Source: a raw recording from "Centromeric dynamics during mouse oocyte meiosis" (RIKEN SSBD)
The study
A collection of confocal time-lapses of mouse oocytes in meiosis, on SUMO, PIAS ligases, Sgo2 and PP2A at centromeres, and on centromeric cohesion.

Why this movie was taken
It is one of several raw recordings of oocytes expressing mNeonGreen-PIAS1(dn)-CENP-C. PIAS1(dn) is the dominant-negative C350S form of this SUMO ligase, here fused to the centromere protein CENP-C. Other oocytes in the set express mNeonGreen-CENP-C without it, presumably as the comparison. Left panel: fluorescence, a maximum projection of 10 planes 2.7 µm apart; green is the fusion, magenta is H2B-mCherry (chromosomes). Right panel: transmitted light, middle plane only. The field is 30 µm (0.068 µm per pixel), so only part of the oocyte is seen. 59 frames, about 15 min apart, 0 to 872.7 min from the start of the recording; no clock is printed and the stage at the first frame is not recorded. Jumps of the whole field are probably the microscope re-centring on the chromosomes. Frames are smoothed, gamma 0.8, with fixed contrast for this movie; a weak channel can be mostly background. Bleaching is uncorrected. The recording was not chosen for what it shows and may be uneventful.

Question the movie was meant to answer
The record states none; presumably, how do chromosomes and the centromere-targeted fusion behave through meiosis when PIAS1(dn) is fused to CENP-C?

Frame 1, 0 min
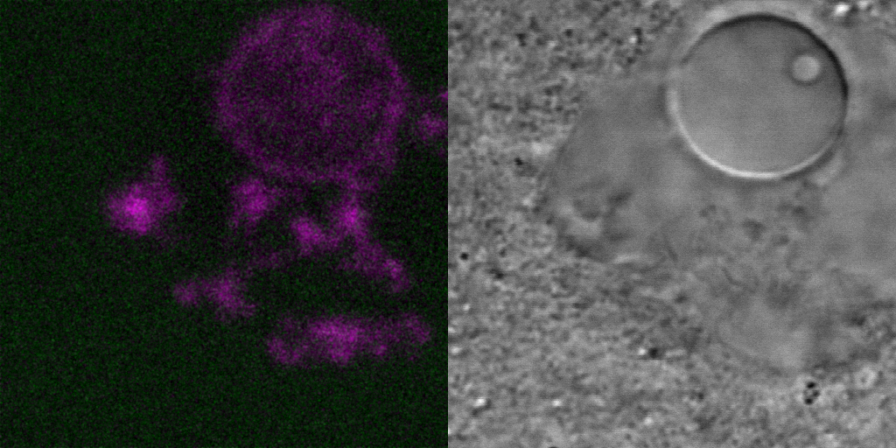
This is a fully grown mouse oocyte at the end of its long prophase I arrest. Its nucleus, the germinal vesicle, holds 20 bivalents, pairs of homologs linked by crossovers and cohesin. When Cdk1 activates, the envelope breaks down, the nucleolus disassembles, and the bivalents condense and are aligned by a spindle built without centrosomes. At anaphase I, separase cleaves arm cohesin, while Sgo2-PP2A protects centromeric cohesin so that sister chromatids stay paired until meiosis II. CENP-C sits at the inner kinetochore, so fusing it to catalytically dead PIAS1 should disturb SUMO ligation right there, with possible effects on kinetochores, alignment or cohesion.

The oocyte is now in late prophase. The nucleolus is still intact, about 11 µm across and smooth-edged with a small vacuole, and H2B-mCherry rims it, the surrounded-nucleolus arrangement typical of transcriptionally silent, competent oocytes. The remaining chromatin lies in separate clumps within the clear nucleoplasm, not yet as individual bivalents. The clear zone has an irregular border with the granular cytoplasm, perhaps an early sign of breakdown, but the envelope probably still acts as a barrier: the faint mNeonGreen signal is higher in the cytoplasm than in the nuclear zone, and no centromeric foci are seen. The fusion has probably been made already and is kept out of the nucleus, although cytoplasmic autofluorescence could contribute. CENP-C without PIAS1(dn) behaves differently: in two same-day oocytes it already marks centromeres at this stage.

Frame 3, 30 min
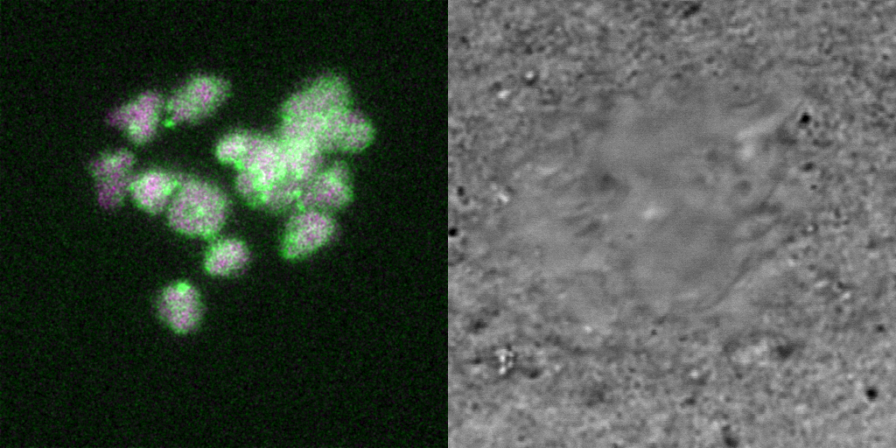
The oocyte has passed through germinal vesicle breakdown into prometaphase I. The nucleolus had disassembled by 15 min, leaving only a round body of about 2 µm, and by 30 min even this is not visible in the transmitted-light plane. Rising Cdk1 activity probably drives this, along with the condensation that turned ragged chromatin at 15 min into smooth, compact bodies, probably bivalents, some still clustered. A granule-poor zone remains around them, perhaps where microtubules are gathering, but no spindle is resolved.

The PIAS1(dn)-CENP-C fusion reaches the chromosomes within this first interval: by 15 min it already coats them and forms brighter foci, and by 30 min the coating is more than twice as strong. So steep a rise, from nothing detectable on chromatin at 0 min, fits a pool made earlier in the cytoplasm and let in when the envelope lost its barrier, with ongoing translation perhaps adding to it. Foci at the ends of some bodies fit mouse telocentric centromeres. The coating exceeds normal CENP-C localization, but it is not peculiar to PIAS1(dn): CENP-C alone also coats the arms just after breakdown in two same-day oocytes. Excess CENP-C binding chromatin is therefore the simpler explanation, and the dead ligase may act beyond centromeres at this stage.

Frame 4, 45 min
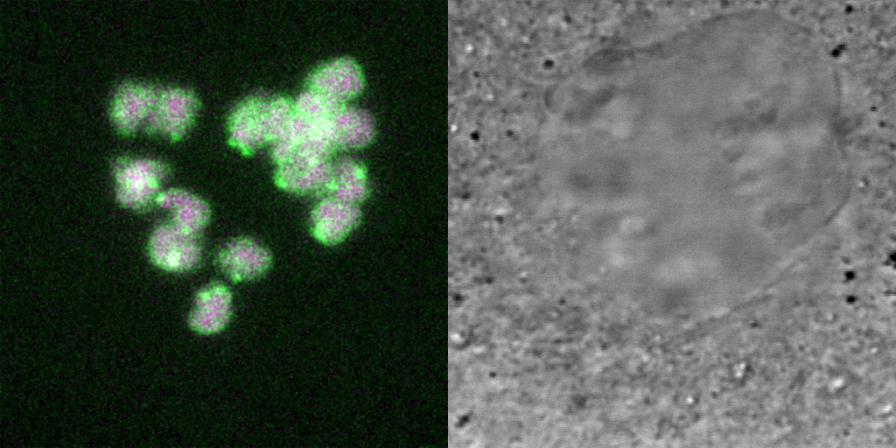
The oocyte is still in early prometaphase I, with its chromosomes resolving into individual bodies but not yet gathering into an alignment. The scattered bodies are rounder and easier to tell apart, consistent with continuing condensin-driven compaction, while one side keeps a dense cluster in which overlap in the projection prevents a count of 20 bivalents. A chromosome-poor space lies between the two groups. A growing microtubule ball could push chromosomes outward, as in other mouse oocytes, but no spindle is visible and the gap may simply be inherited from the nuclear layout.

Transmitted light now shows a granule-free zone about 20 µm across, bordered partly by a thin, sharp line. This is probably a remnant of the nuclear envelope or lamina, perhaps made visible by a change of focal plane. It no longer works as a barrier, since the fusion reached the chromatin by 15 min; a CENP-C oocyte from the same day shows a similar outline after its nucleolus has gone.

PIAS1(dn)-CENP-C coats the chromosomes slightly more strongly than at 30 min, and more discrete foci stand out at their edges, suggesting continued loading on centromeres and on wider chromatin.

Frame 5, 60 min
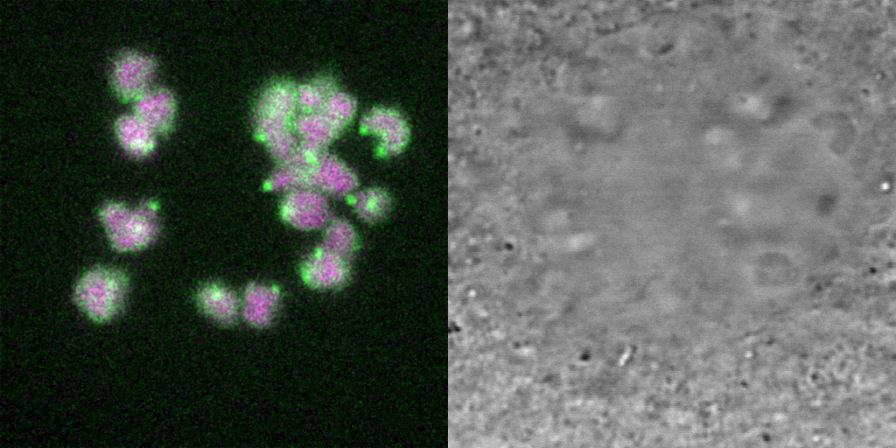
The oocyte is now in prometaphase I proper: the sharp envelope line has gone from the imaged plane, and the border between the clear zone and granular cytoplasm is more diffuse, so breakdown is probably near completion. The chromosomes have moved apart, their spread widening from about 18 to 22 µm around an enlarged empty centre. This weakens my suggestion that the gap was simply inherited and favours a growing central microtubule mass pushing chromosomes outward, although the spindle is unlabelled.

A few chromosomes now extend narrow, focus-tipped points, at least two facing the empty centre, suggesting early microtubule pulling on centromeres. One curved body carries foci at both tips, as expected for a bivalent whose homologous centromeres lie at opposite ends.

PIAS1(dn)-CENP-C is weaker along the chromosomes relative to H2B, while its foci stand out better. The fusion may be leaving the arms, though less overlap in the projection and bleaching could contribute.

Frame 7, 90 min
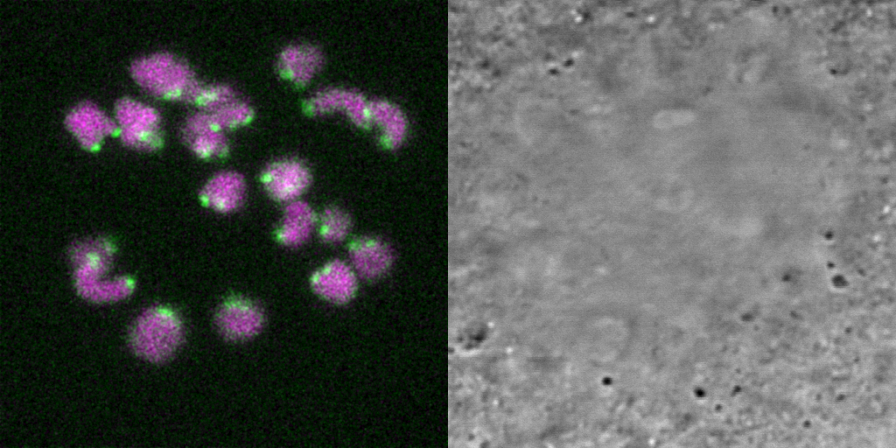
The oocyte remains in prometaphase I, and its bivalents now appear to be orienting on a central microtubule mass. By 75 min the dense cluster has loosened, and by 90 min most chromosomes lie around an open, off-centre space, with a few nearer the middle. Many centromere foci sit on the side facing that space. Microtubules probably hold or pull the kinetochores inward while chromokinesins push the arms outward; in other mouse oocytes, stable end-on attachments come hours later. No metaphase plate has formed, and the unlabelled spindle is still inferred.

PIAS1(dn)-CENP-C has largely left the arms and concentrates at centromeres. Because the foci stay bright as the coating fades, bleaching or reduced overlap alone cannot explain the change, which strengthens the earlier reading. Release of loosely bound protein, or tighter CENP-C binding at centromeres, could account for it. Elongated bivalents keep foci at their ends, with no clear sign of homologs separating, so arm cohesion appears intact so far.

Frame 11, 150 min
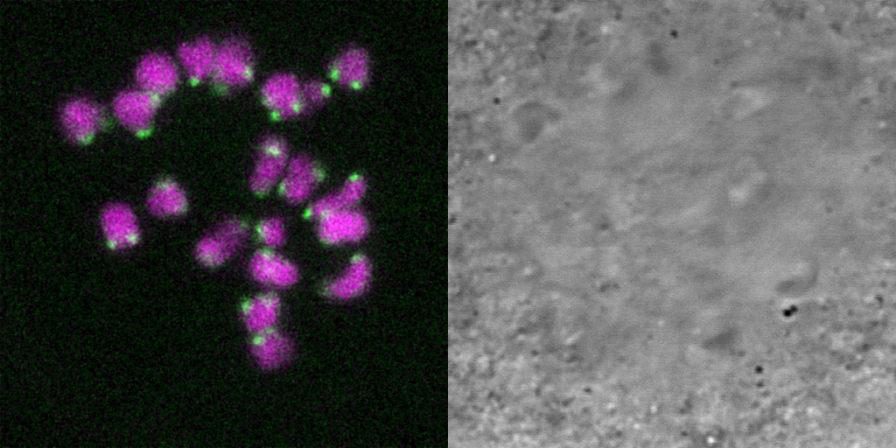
The oocyte is still in prometaphase I, and its bivalents keep changing places without congressing. They shift by several micrometres between frames, yet the longest span of the group stays at about 24-26 µm, with no plate or clear shared axis by 150 min. The open space seen at 90 min was not a stable landmark, so it is weaker evidence for a central microtubule mass than I suggested. Chromosomes on the surface of a microtubule ball could still appear across its middle in a projection.

Several bivalents carry both foci on one side, and those along one edge point them inward, suggesting that many have not bi-oriented. A few elongated ones have foci near opposite ends, perhaps under early tension. Changing, unstable attachments probably drive the reshuffling. In two same-day oocytes with CENP-C alone, many bivalents were already drawn out along a common direction about 2.5 h after breakdown, so bi-orientation may be slow here. Few oocytes are available, and not every other PIAS1(dn) oocyte is slow, so the fusion cannot be blamed yet.

Even less PIAS1(dn)-CENP-C remains on the arms, while centromere foci persist. No bivalent has clearly separated, so arm cohesion still appears intact.

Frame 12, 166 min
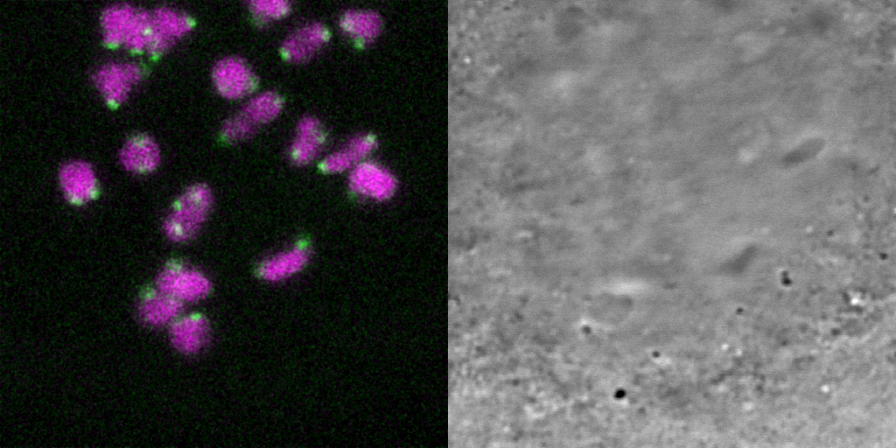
The oocyte remains in prometaphase I, but a common direction may be emerging among its bivalents. About five elongated ones, several with PIAS1(dn)-CENP-C foci at or near opposite ends, now lie with roughly parallel long axes. A few leaned this way at 150 min, so my statement that there was no shared axis was probably too strong. Kinetochores being drawn toward opposite sides of a microtubule mass that is beginning to bipolarize could produce this, though the spindle is unlabelled and one time point could align by chance.

No plate has formed: the crowded middle has opened, while other bivalents remain compact or clustered, some with both foci on one side. Part of the displacement is shared with the cytoplasmic granules, so it is drift or re-centring. A chromosome is now cut by the field edge, making the overall spread a minimum.

Centromere foci persist, and paired homologs still appear joined, giving no sign of premature loss of arm cohesion.

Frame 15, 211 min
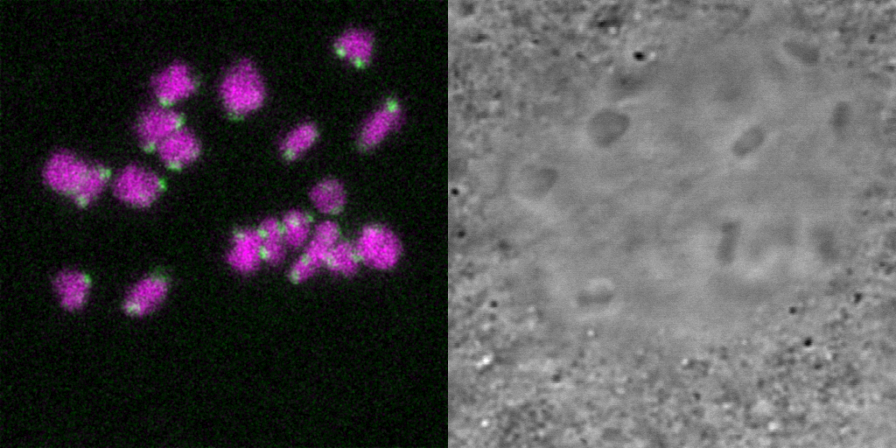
The oocyte is still in prometaphase I, with its bivalents sharing a tilt but still not congressing. Several elongated bivalents keep roughly parallel axes at 181 and 196 min, some with PIAS1(dn)-CENP-C foci at opposite ends, so the alignment at 166 min was probably more than chance. It fits early bipolarization of the unlabelled microtubule mass, although many compact bivalents still carry both foci on one side.

By 211 min about half a dozen bivalents crowd into an uneven row about 11 µm long. This is local clustering, not a plate: their axes are mixed, and the others remain scattered over at least 22 µm. The chromosomes enclose an open middle at 196 and 211 min, inside a persistent granule-poor zone. In other mouse oocytes, chromosomes form a belt around the young spindle before bi-orienting, a possible parallel here.

Centromere foci persist, and no bivalent clearly splits into separate homologs.

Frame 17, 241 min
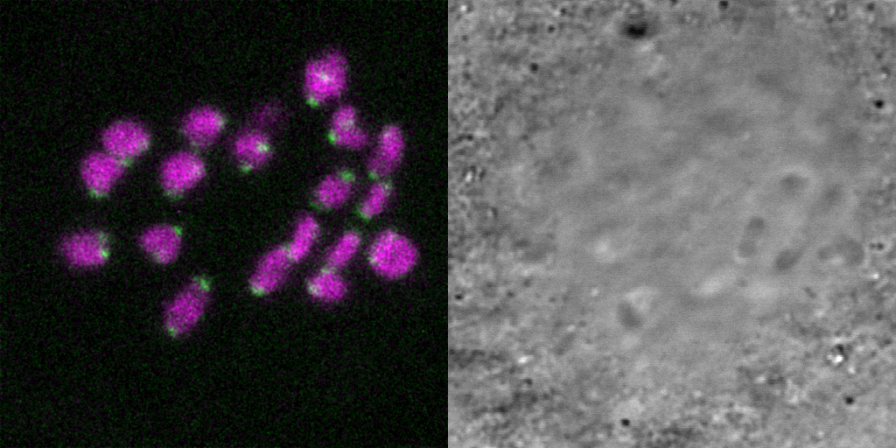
The oocyte remains in prometaphase I, and more of its bivalents are coming under a shared direction of pull. The row at 211 min had already broken up by 226 min, so it was a passing cluster, not the start of a plate. By 241 min about seven bivalents have roughly parallel long axes, most of them on one side of the chromosome group, and several carry PIAS1(dn)-CENP-C foci at or near opposite ends. Homologous kinetochores are probably being drawn toward opposite poles of a bipolarizing spindle, still unlabelled, which strengthens the earlier reading.

The other side lags: its bivalents are rounder, some with foci visible on only one side, although end-on views could also look round. Chromosomes still surround an open middle over about 24 µm, with no congression.

About 19 bodies can now be distinguished, one faint and probably near the edge of the imaged depth. That is close to the expected 20 bivalents and argues against widespread homolog separation, so arm cohesion is largely intact.

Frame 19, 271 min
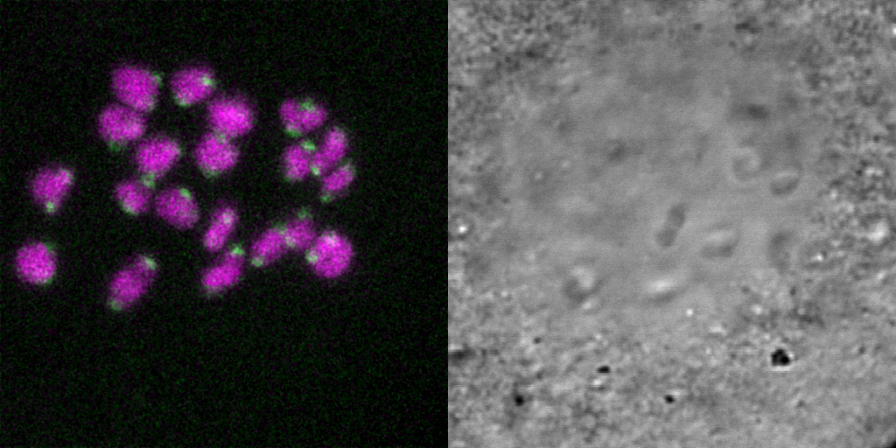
The oocyte remains in prometaphase I: its bivalents hold their shared direction of pull but still do not congress. At 256 min several crowded into a short row and a neighbouring knot on the more aligned side, and by 271 min these had loosened, another passing cluster. About six elongated bivalents there keep roughly parallel axes, some with PIAS1(dn)-CENP-C foci at opposite ends, so the orientation outlasts the reshuffling, as expected if a bipolarizing spindle, still unlabelled, sets it.

On the lagging side, bivalents remain rounder, but a few now carry foci at opposed edges along about the same tilt, suggesting that some are starting to bi-orient. The group looks tighter in one direction, about 16 µm instead of 19 µm, with several bodies nearer the middle. This could be early inward movement or only rotation, since one time point shows it.

All 20 expected bodies can now be distinguished, strengthening the view that homologs remain joined and arm cohesion holds.

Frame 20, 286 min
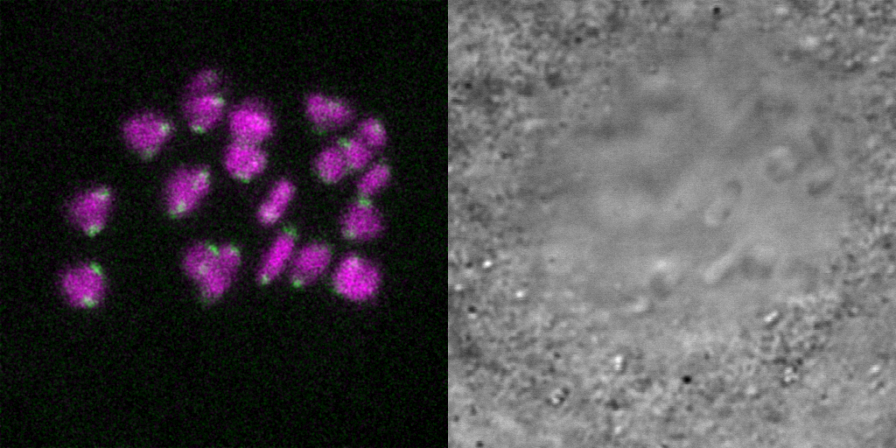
The oocyte remains in prometaphase I, and its lagging bivalents are now catching up in orientation, though not in position. On that side at least four rounder bodies carry PIAS1(dn)-CENP-C foci at opposed edges, on roughly the same tilt as the elongated bivalents. One of the outermost showed only one clear focus at 271 min and now shows two. Homologous kinetochores are probably being drawn toward opposite poles across most of the group, although foci in a projection cannot prove stable bi-orientation.

One narrow bivalent near the middle has foci at both tips, about 4 µm apart, suggesting tension resisted by arm cohesion. The group is still about 16 µm across in its shorter direction, so the tightening was not confined to one time point, but it has gone no further and no plate has formed. Two or more bivalents now overlap in a new cluster, preventing a firm recount; no homologs clearly separate. The common shift is largely re-centring.

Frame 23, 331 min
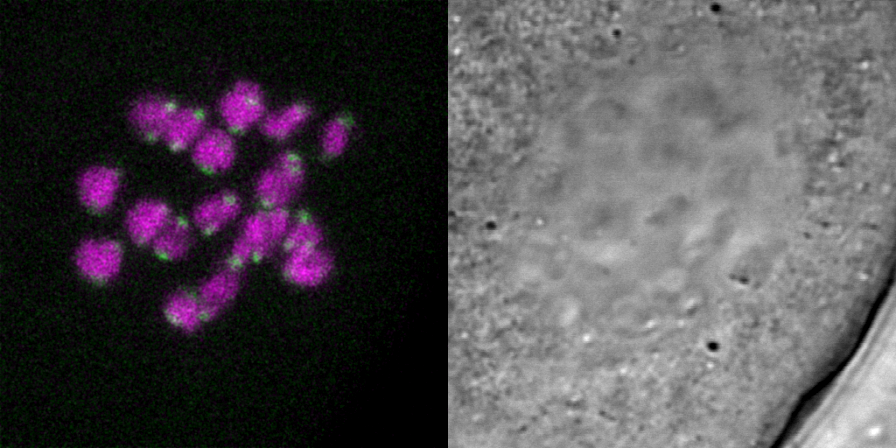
The oocyte is still in prometaphase I, and its bivalents are gathering into a smaller group without forming a plate. Between 286 and 331 min the group's extent along the shared tilt falls gradually from about 21 to 18 µm, and its extent across that tilt falls just as much. Congression would mainly narrow the group along the spindle axis, so this looks like overall contraction, perhaps as the spindle compacts or turns. Several elongated bivalents across the group carry PIAS1(dn)-CENP-C foci at opposite ends, including one near the middle, consistent with more balanced poleward pulling. Others remain round or clustered. One bivalent faded almost completely, probably leaving the imaged depth, which also trims the group. In two same-day oocytes with CENP-C alone, the bivalents had already packed into a band about 4 h after breakdown, whereas this group remains nearly as wide along the tilt as across it at over 5 h.

The cortex has entered the imaged plane, its distance from the chromosome group shrinking from at least 22 to about 15 µm. Re-centring alone cannot change that distance, but oocyte rolling or refocusing could. Actin-driven migration usually advances a spindle pole-first; here the bivalent axes run roughly parallel to this cortex, so I would not call it migration yet.

No homologs clearly separate.

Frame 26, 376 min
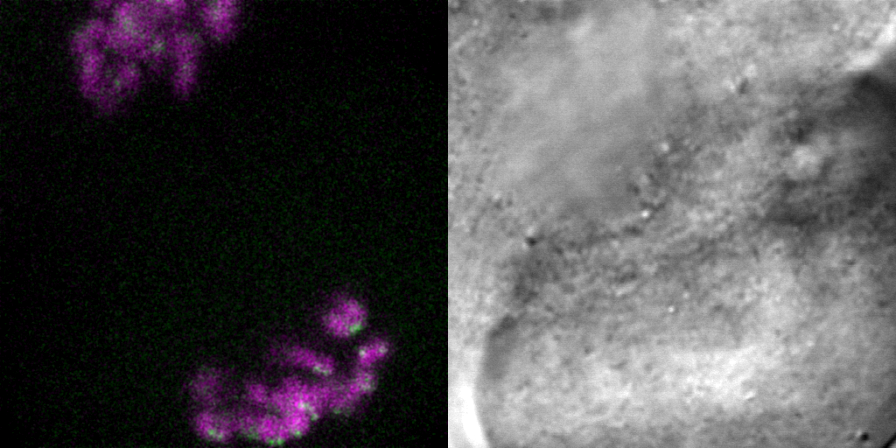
The oocyte has entered anaphase I without forming a visible metaphase plate. At 346 min the bivalents are still joined and spread over about 17 µm along their shared axis. By 361 min roughly 35 smaller bodies stream in opposite directions along that axis, many with PIAS1(dn)-CENP-C foci leading, and by 376 min the groups are about 25 µm apart with no laggards visible between them. This synchronous separation points to APC/C activation and separase cleaving arm cohesin. Several bodies at 361 min carry paired foci, and the count fits homologs better than chromatids, so sister centromeres probably remain joined.

Anaphase starts about 5.5 h after envelope breakdown; in one other mouse strain polar bodies appear at 7.5-9.5 h, and reduced Mad2 shortens this [PMC2082075]. A weakened spindle checkpoint could explain the timing here. Another PIAS1(dn) oocyte of the same day divided just as early but after aligning its bivalents, while a third had not divided by 873 min. Nor had two CENP-C oocytes, so early division is not a constant result of the fusion.

The cortex notches between the groups at 361 min and indents on both sides by 376 min. Because the division axis ran parallel to the nearby cortex, apparently without spindle migration, the oocyte is probably making an abnormally large polar body or near-equal halves.

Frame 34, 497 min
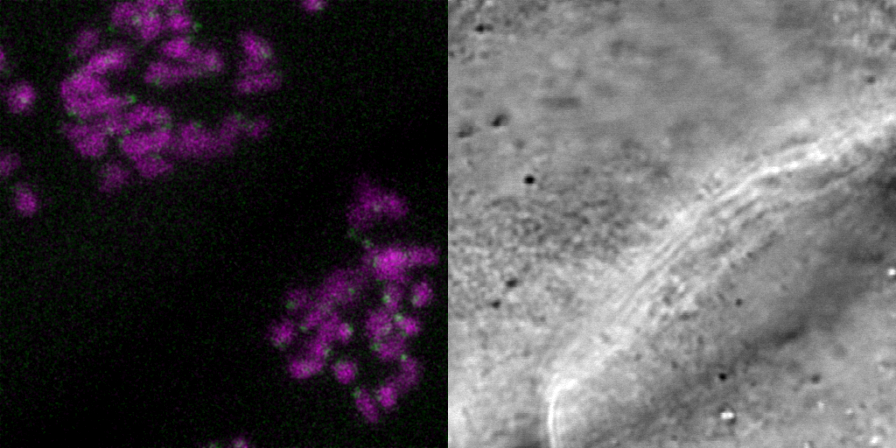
The oocyte has completed its first division into two large cells, and both chromosome sets are probably in a prometaphase II-like state. The furrow cut deeply by 391 min, and by 421 min a continuous boundary crosses the field. The smaller cell was at least 30 by 20 µm in the imaged plane at 391 min, supporting an abnormally large polar body from division without spindle migration.

The chromosome groups stood about 30-33 µm apart and packed into dense curved masses from 391 to 451 min. While packed, they took PIAS1(dn)-CENP-C back onto wider chromatin: its level relative to H2B more than doubles from 346 to 421 min, then falls to the earlier level by 466 min. Packing alone should raise both labels equally, although overlapping foci contribute. Since the fusion also coated chromatin around envelope breakdown, this binding may be favoured when Cdk1 activity is low. By 481 min both sets had loosened into scattered condensed bodies and moved back to about 22 µm apart, with no sign of nuclei. Cdk1 rebound and new spindle assembly probably drive this; the large polar body may have inherited enough cytoplasm to follow.

PIAS1(dn)-CENP-C foci persist in both sets. Each shows roughly 20 or more bodies, perhaps over 25 in the larger cell. Excess over 20 could mean premature sister separation, but chromatid arms of intact dyads can look like separate bodies, so centromeric cohesion remains undecided.

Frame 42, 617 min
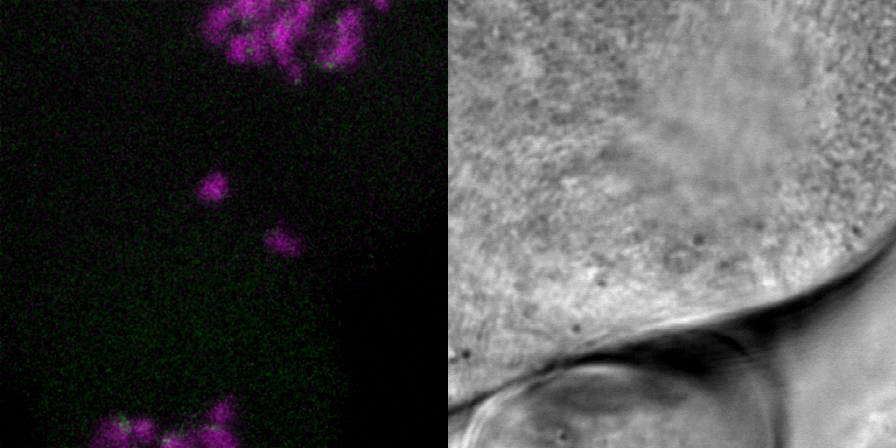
Both sister cells remain in a meiosis II-like M phase, with condensed chromosomes and no nuclei, but neither has assembled an orderly metaphase II plate. In the larger cell, most chromosomes stay grouped at the field edge, while two or three bodies about 2 µm wide lie well apart from them from 572 min on. By 617 min two remain visible within or beside a granule-poor zone, probably the unlabelled spindle's region. They may be chromosomes stranded near a pole, or single chromatids whose centromeric cohesion failed; their size cannot decide.

In the large polar body, a dense bar about 9 µm long forms by 572 min, with several bodies beside it carrying PIAS1(dn)-CENP-C foci on their oocyte-facing tips. This suggests poleward pulling on centromeres, perhaps within a disordered spindle, rather than synchronous anaphase II. That set is then largely lost past the field edge.

The polar body now looks rounder, about 20 µm across, suggesting reduced contact with the oocyte, although refocusing could sharpen its outline.

